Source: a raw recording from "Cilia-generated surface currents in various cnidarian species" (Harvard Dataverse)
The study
Live cnidarians of many groups (corals, anemones, hydrozoans, jellyfish and others) were filmed after a concentrated suspension of fluorescent beads was applied, to trace any water movement along the body surface. There are usually three specimens or colonies per species, with no recorded treatments or controls.

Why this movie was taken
It is one recording of this survey, not chosen for what it shows. It films live Anthopleura elegantissima, specimen #3, a solitary sea anemone polyp with tentacles around an oral disc (general knowledge, not archive metadata). Beads of 63-75 µm are the bright dots, clumps or out-of-focus discs; glow enlarges them. Cilia and tissue are not labelled; tints depend on the lighting. Magnified colour video under red fluorescence lighting; orientation and scale unknown; the round black border is the edge of the optics. Single view: 300 frames, 0.1668 s apart (one in five kept), from 12.0 to 61.9 s of a 187 s video, excerpted for a steady view. When beads were added is not recorded. Beads can also move by sinking, leftover flow or the animal's own movements, and can stick in mucus; whole-view shifts and focus or brightness changes can come from the camera.

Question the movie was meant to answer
Do beads move along the animal's surface, and if so where, in which direction and how fast?

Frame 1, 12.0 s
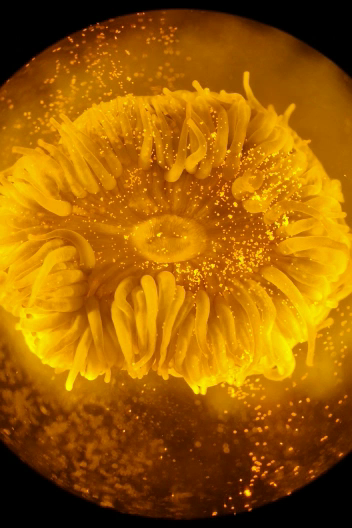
This is an expanded sea anemone polyp, its oral disc exposed inside a crown of hollow, muscular tentacles. The mouth sits on a raised, finely ribbed lip. The faint radial lines around it probably mark where the internal mesenteries attach to the disc. In other anemones, the surface epithelium carries cilia that beat in a mucus film. They typically sweep debris outward across the disc and along tentacles to their tips, while cilia in the throat and its grooves (siphonoglyphs) move water in and out of the gut. In some species food cues reverse the beat at the lips, so one surface can both clean and feed. The beads test for such transport: inert particles carried steadily along the epithelium would reveal its direction and speed.

The animal is open and not retracted, though many tentacles curl or drape inward over the disc and a few beside it look short and blunt, perhaps partly contracted. Beads already lie across the disc, densest on one side of the mouth and among the neighbouring tentacles, with only a few on the lip. That unevenness could reflect where they were dropped, mucus trapping or earlier transport; one still cannot separate these. Beads beyond the crown offer a comparison for drift off the animal.

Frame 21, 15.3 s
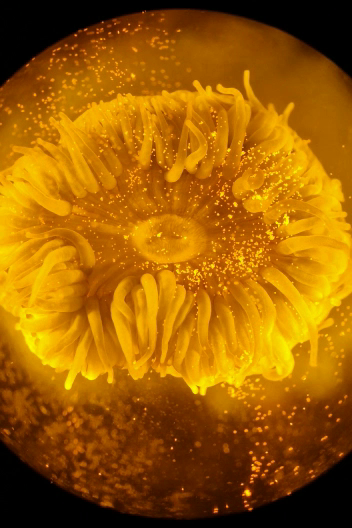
The polyp stays expanded while two bead populations behave differently over it. The sharp beads in the clusters beside the mouth, on the lip and along the tentacles hold their places, probably caught in mucus or resting on the epithelium. Above them, softer-focused beads travel steadily. They come from the margin on the bead-dense side, pass inward over its tentacles and the dense patch at about 1.4% of the crown's width per second, cross the mouth, and leave over the tentacles of the far side. They run over tentacles, grooves and lip without turning to follow them, and enter at one margin to leave at the other. That fits water flowing across the animal better than a ciliary sweep, which in other anemones typically runs outward from the mouth. How high they travel is not recorded.

Beads off the animal move too, the fastest, beyond the far tentacles, at over 3% of the crown's width per second. Leftover flow from adding the beads is a likely cause.

Meanwhile one rim tentacle bends into a wavy curve, probably as longitudinal muscle shortens unevenly around its fluid-filled core.

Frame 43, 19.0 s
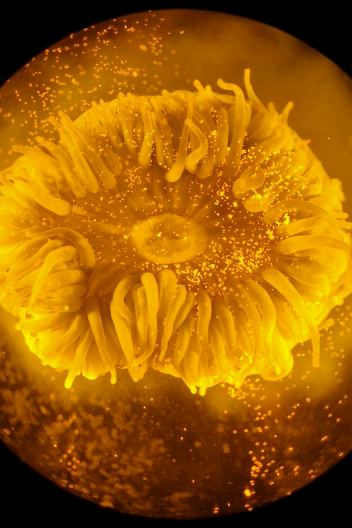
Water keeps carrying beads across the polyp while its surface load stays put. The soft-focused beads still stream from the bead-dense margin over the dense patch toward the mouth, at about 1.4% of the crown's width per second, and from the mouth out over the far tentacles. The sharp beads below them hold their arrangement on the lip and in the dense patch, so the passing stream neither dislodges nor drags them. Retention by mucus or weight would explain this. It does not show that the cilia are idle.

On one draped tentacle two sharp beads creep slowly toward the disc. Being in focus, they lie near the tissue, and they may be sinking, sliding in the groove or moved weakly by cilia.

Off the animal, some beads drift obliquely toward the crown while others beyond the far tentacles move away several times faster. Opposing streams suggest circulating water rather than suction by the polyp. The wavy rim tentacle lifts its tip slightly outward, probably through a change in longitudinal muscle tone.

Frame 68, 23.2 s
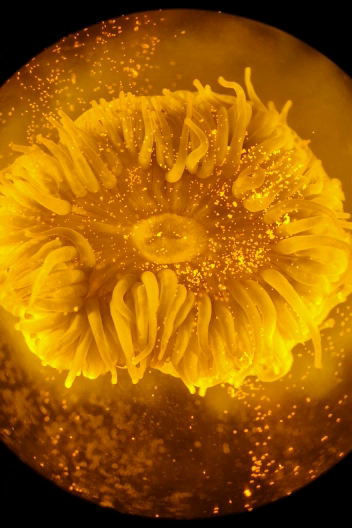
The polyp holds its posture while the stream of soft-focused beads continues over it, from the bead-dense margin to the mouth and out over the far tentacles, now at about 1.2% of the crown's width per second over the patch. The sharp beads on the lip and in the dense patch remain in place beneath, after about 11 s. Along the draped tentacles they have shifted outward by a fraction of a percent of the crown's width, as has at least one tentacle tip, so part of this is a small postural change.

The two sharp beads creeping toward the disc over one draped tentacle slow as they reach the beads resting there. That looks like settling, though a weak near-surface current could have moved them.

The crown is nearly motionless, so muscle is not stirring the water much. Beyond the far tentacles the fast outgoing beads have slowed to about three-quarters of their first speed. A decaying current fits water still settling after disturbance, and the stream over the disc is probably part of the same circulation.

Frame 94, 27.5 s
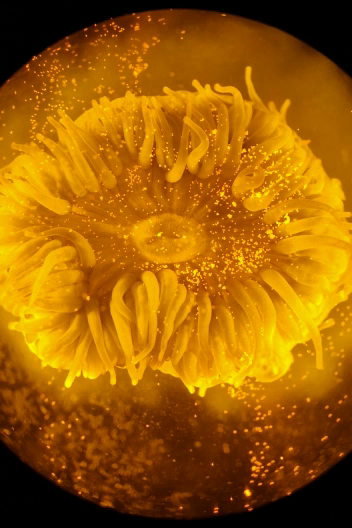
The water over the polyp begins to turn. Soft-focused beads still cross the dense patch toward the mouth at about 1.2% of the crown's width per second, but their paths now lie flatter, and beads over the tentacles next to the patch curve outward to that margin. On the far side they still run outward over the tentacles, more slowly. Beyond those tentacles the outgoing beads have fallen to about half their first speed. Changing course over the animal while the outer current dies away suits one dish circulation rearranging itself. A ciliary current fixed to the epithelium should have kept its direction.

The sharp beads on the lip and in the dense patch keep their places, about 15 s into the recording.

The polyp makes small postural adjustments at its margin. The wavy rim tentacle's tip dips around 24-25 s, reversing its earlier lift, and one or two rim tentacles elsewhere swing slightly outward, probably through separate changes in longitudinal muscle tone.

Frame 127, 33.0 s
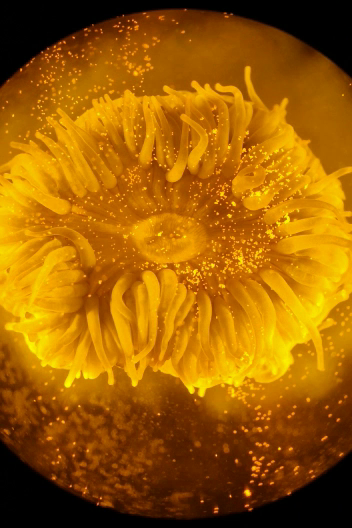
The polyp abruptly swings or pushes one rim tentacle outward on the side where beads are densest. The tip appears beyond its neighbours within about half a second, near 31.2 s, and then stays out. Such speed points to muscle, probably uneven longitudinal shortening that bends the tube, more than to slow straightening by internal fluid pressure. No bead is seen to trigger it and the neighbours do not join in.

The water over the animal reverses in part. On the far side, soft-focused beads that had been leaving over the lower tentacles turn and begin to move inward toward the disc. Beads from the dense patch still head toward the mouth at about 1.2% of the crown's width per second, then bend past it and out over the adjacent margin. Off the animal, drift at several places also falters or turns in this interval. Water over and around the polyp is therefore changing course together, which favours dish circulation over a reversal of cilia.

Sharp beads on the lip and in the patch remain still through about 21 s.

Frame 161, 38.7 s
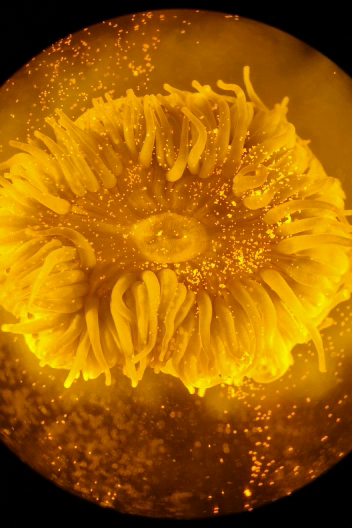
The polyp snaps back the rim tentacle it had put out. The tentacle stays extended for about five seconds in all, then disappears among its neighbours within about a third of a second, near 36.3 s. Longitudinal muscle contraction fits this speed. It came out almost as fast, so both moves may be bending rather than slow filling and emptying. No bead visibly triggers it and adjacent tentacles do not follow. On the opposite margin another tentacle keeps reaching slowly outward.

The crossing stream over the disc is failing. Fewer soft-focused beads pass over the dense patch. Many now curve around the mouth and out over the neighbouring tentacles, at up to about 1.2% of the crown's width per second, while on the far side the flow is mixed, mainly inward over the lower tentacles. Beads beyond the near margin, which had been drifting toward the crown, now drift away. The sharp beads on lip and disc stay where they are, still about 27 s in, so the turning water does not carry them with it.

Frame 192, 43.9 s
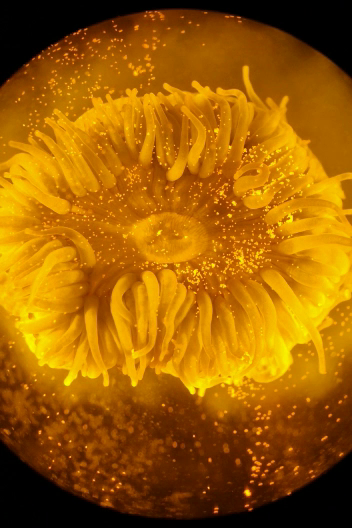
The polyp starts to move tentacles on widely separated parts of its crown. A rim tentacle on the bead-dense side, probably the one withdrawn earlier, comes out again over about two seconds from 39.7 s, more slowly than its first swing. Then, within little more than a second, the tentacle that had been reaching out on the opposite margin pulls in (from about 42.7 s) and the wavy tentacle drops (43.4-44 s), with small twitches elsewhere. Near-simultaneous contractions this far apart suggest excitation carried round the crown, probably by the nerve net, although a shared stimulus or coincidence remains possible. The whole view does not shift, so the tentacles themselves moved. The looped tentacle beside the disc has loosened slightly.

Over the disc few soft-focused beads remain, some still passing the mouth and a few now heading outward over the dense patch, against the earlier stream. On the far side most move inward over the lower tentacles. This turn began before the tentacles did, so they did not cause it. Sharp beads on lip and patch stay in place.

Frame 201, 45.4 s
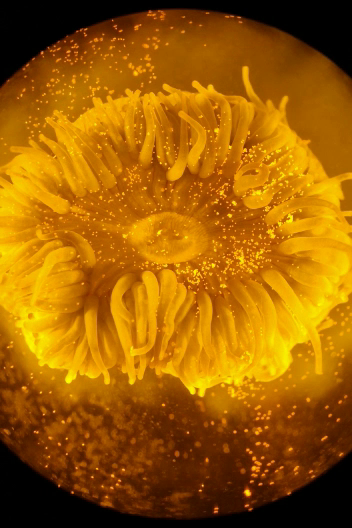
The polyp is in a bout of small contractions spread around its crown. Several tentacles on different sides shift within these 1.5 s, more than at any time so far. On the margin roughly a quarter-turn from the densest bead patch, a draped tentacle holds its free tip bent into a small hook, and a few tentacles farther along pull their tips slightly inward. Probably their longitudinal muscles are shortening, more on one side where a tip bends. The spread over separate sectors makes shared excitation through the nerve net more likely than a chance run of independent twitches, though it cannot be read directly.

The lip joins in. One end of it swells outward toward a small bead clump that itself does not move, lengthening the raised lip by under a tenth. Radial or circular muscle around the mouth could do this. The disc does not fold, so this is not a general retraction.

Sharp beads on lip and disc hold their pattern. The sparse soft-focused beads over the far tentacles continue mainly inward.

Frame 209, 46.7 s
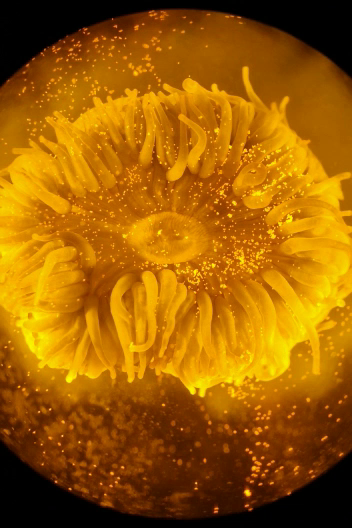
The polyp's bout of tentacle movement peaks with a fast flick. Until about 46.0 s the rim near the draped tentacles is quiet. At 46.2 s a blurred tip shows above it, and by about 46.4 s a blunt, rounded end rests there, seen nearly end-on. A swing within a third of a second points to muscle, probably longitudinal fibres shortening on one side and bending the fluid-filled tube. The thick tip may partly be foreshortening. The adjacent draped tentacles do not swing with it, but tips on other margins are shifting at about the same time, so the flick belongs to wider activity even if its neighbours stay behind. A bead or two appear just beyond the tip, possibly displaced by it.

Meanwhile the looped tentacle gradually tightens, narrowing its central gap. It could be a grasping curl, though no capture is visible. Its coil shifts position, and stuck beads around it ride back toward the mouth, a tissue movement that could pass for transport. Beads on the lip and patch otherwise keep their places.

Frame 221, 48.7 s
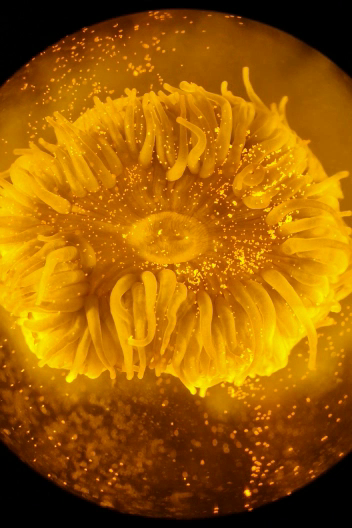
The polyp's burst of movement subsides into scattered adjustments. At the rim beside the recent flick, the blunt end settles lower against the margin, while a slender tip a short way along rises clear of its neighbours at about 47.6 s. It could be late spread through the nerve net or independent activity. The looped tentacle winds further, its open loop becoming a tight spiral, and beads stuck around it are carried with the tissue. Sustained curling like this probably reflects longitudinal muscle shortening on the inner side. On the bead-dense side, a long tentacle that has hung beyond the margin since early in the recording eases inward.

The lip keeps its new, slightly longer outline. Beads on it stay put, while those in the dense patch begin a barely resolvable shift outward, less than 0.3% of the crown's width. The few soft-focused beads over the disc now run outward toward the bead-dense margin, opposite to the stream at the start, at roughly 1.5% of the crown's width per second. Few are left, so this reversed flow is thinly sampled.

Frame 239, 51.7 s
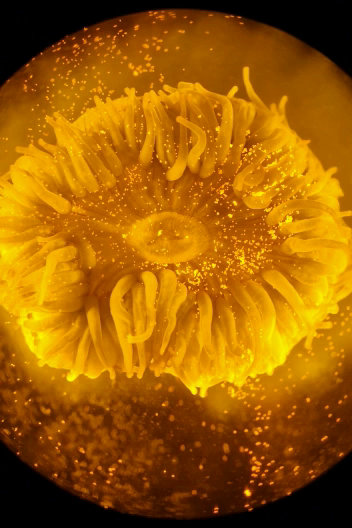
The polyp sharply withdraws the long tentacle that has hung beyond the bead-dense margin since the recording began. After easing inward for about two seconds it loses much of its visible length between about 49.1 and 49.9 s, leaving a short stub. Longitudinal muscle contraction that shortens or folds the tube and displaces its fluid would fit; the slow easing may have been a tone change before it. Beside it, folds of the same margin also flatten, so the contraction is shared locally. This is not the tentacle that reached out at about 40 s. That one, farther round, stays out until it too begins to draw in at about 51.2 s. Across the rim, the slender raised tip leans outward.

The oral disc stays open and beads on the lip remain fixed. In the dense patch they creep outward slightly, and they had begun to do so before this withdrawal. The rare soft-focused beads over the disc continue outward over the bead-dense side. Neither contraction starts this flow, which already ran that way.

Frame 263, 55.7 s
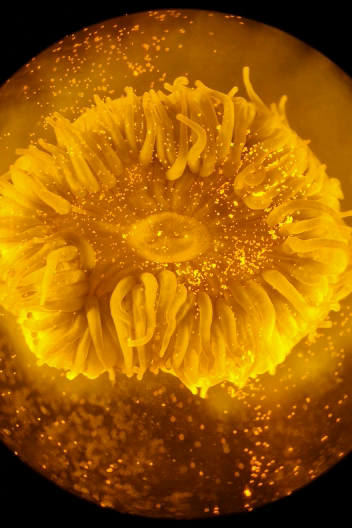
The polyp finishes drawing in the rim tentacle it had put out at about 40 s. This withdrawal takes roughly two seconds and is complete by about 53.5 s, much slower than the snap at 36 s, so longitudinal muscle need not act at full speed each time. At the rim behind the draped tentacles, a quarter-turn from the dense bead patch, a low blunt end rises over about three seconds into a rounded knob just above its neighbours. It could be gradual straightening under internal fluid pressure or slow bending seen nearly end-on. The tight spiral holds, suggesting sustained muscle tone.

Lip beads keep their pattern. The dense patch has spread outward by about 0.4% of the crown's width since 44 s, and beads on the draped tentacles have moved farther in the same sense. Nearby tentacle tips have also shifted outward, so posture explains some of it; a slow outward cleaning creep is not excluded.

The few soft-focused beads over the disc still move outward over the bead-dense side, while beads on the far side drift inward.

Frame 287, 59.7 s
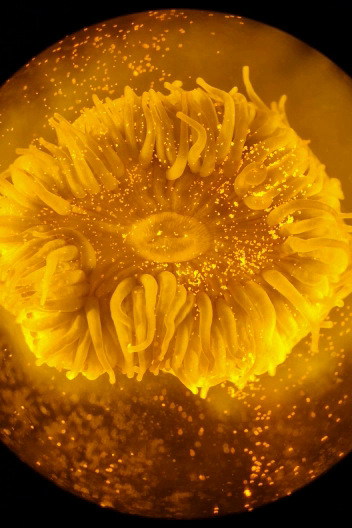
The polyp slowly lets out the long tentacle on the bead-dense side that it had pulled in at about 49.5 s. From a short stub it lengthens gradually over about four seconds, reaching well past the margin by 59.7 s. The contrast fits a fluid-filled tube: contraction of longitudinal muscle empties or folds it in less than a second, and relaxation lets internal fluid pressure straighten it over several. It lies some way round from the tentacle that swung out at 31 and 40 s, so more than one tentacle in this half of the crown is active.

On the rim behind the draped tentacles, the rounded knob sinks gradually as the tip beside it swings outward. The knob's earlier rise was therefore a brief posture change.

Lip beads stay fixed, while patch and draped-tentacle beads continue their small outward shift. A few soft-focused beads pass outward above them, at about 2% of the crown's width per second, many times faster than the shift below. The two are clearly separate motions.

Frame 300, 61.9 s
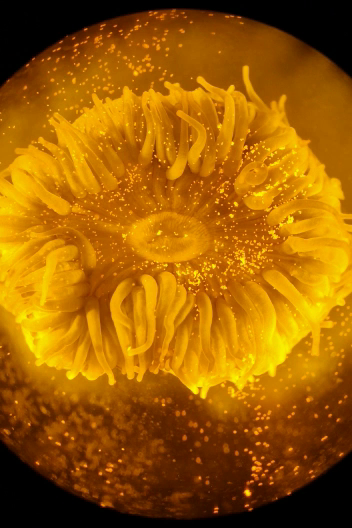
The polyp holds nearly still for this last 2.2 s. The long tentacle on the bead-dense side stays out, its tip reaching slightly farther, which fits relaxed longitudinal muscle with internal fluid pressure keeping the tube straight. The looped tentacle stays tightly curled, and the oral disc remains open.

After about 50 s, beads lying on the animal have kept their neighbours but spread slightly away from the mouth: about 0.5% of the crown's width in the dense patch, nearly all of it since 44 s, and about 2% along the draped tentacles and near the loop. Tentacle tips and the edge of the lip also moved outward, though less. Stretching or bending tissue carries at least part of this, and a very slow ciliary-mucus creep may add to it.

The few soft-focused beads still over the disc move outward over the bead-dense side, opposite to the opening stream. A current that reverses across the whole animal, while the beads beneath barely move, is most likely dish water. Whether cilia beat under the mucus remains unseen.

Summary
An anemone's tentacles are fluid-filled tubes. Muscle shortening bends or withdraws them, and internal pressure re-extends them. In other anemones, cilia under mucus carry particles across the disc and tentacles; in corals too, cilia are thought to move particles toward or away from the mouth [PMC7200650].

From 12.0 to 61.9 s this polyp stays open, with no general retraction. It is nearly still until about 31 s apart from a wavy rim tentacle. On the bead-dense side one rim tentacle swings out at 31.2 s, snaps back at 36.3 s, and one at or near that site comes out again from about 40 s and is drawn in by 53.5 s. A second, long tentacle there hangs out from the start, contracts at 49.1-49.9 s and slowly re-extends from about 56 s. From about 43 to 47 s tentacles on separate parts of the crown contract within seconds of each other, one flicks in a third of a second (46.2 s), and one end of the lip swells. A looped tentacle tightens into a spiral by 48.7 s.

Two bead populations differ. Sharp beads on the lip, disc and tentacles stay almost in place. Softer-focused beads travel over the animal throughout, many at first and few over the disc later.

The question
Partly answered. Beads do move over the animal, but probably mostly in the water above it. At first they stream from the bead-dense margin over the dense patch to the mouth (1.2-1.4% of the crown's width per second) and out over the far tentacles. Around 28-40 s this turns; later most beads over the far side's lower tentacles move inward and the few over the disc run back toward the bead-dense margin (about 1.5-2.5% per second). The stream ignores tentacles, grooves and lip, changes course together with water off the animal, and accompanies an outer current that fell from over 3% to under 1% per second by 33-39 s. Leftover or thermal circulation is the likeliest cause; a ciliary share is not excluded, because bead height is unknown.

On the surface itself, beads spread outward from the mouth very slowly: about 0.5% of the crown's width in the dense patch, nearly all after 44 s, and about 2% along the draped tentacles and near the loop in 50 s. Tissue moved outward too, though less, so ciliary creep is possible but not separated from posture. Two in-focus beads crept toward the disc over one draped tentacle and stopped by about 24 s, perhaps settling. Ciliary beating itself is not shown, either way.

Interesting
1. The current over the animal reverses while resting beads barely move. This probably reflects dish circulation above a mucus-held layer, rather than ciliary reversal. Confidence: high for the reversal on the far side, moderate over the sparsely sampled disc, moderate for its cause. Test: repeat with the water left to settle, with a dead or cilia-arrested animal, and with side-view focusing to give bead height.

2. Tentacles far apart, and the lip, move within a few seconds around 43-47 s after a quiet half minute. Shared nerve-net excitation would explain it; a common stimulus or coincidence could too. Confidence: high for the cluster, moderate for coordination. Test: record electrically or image calcium during spontaneous bouts.

3. Stuck beads drift outward, faster on some tentacles than on the disc. Slow mucus clearance and tissue stretch would look alike. Confidence: moderate for the drift, low for the cause. Test: mark the epithelium, follow beads relative to it for many minutes, and image cilia directly, with and without food extract.

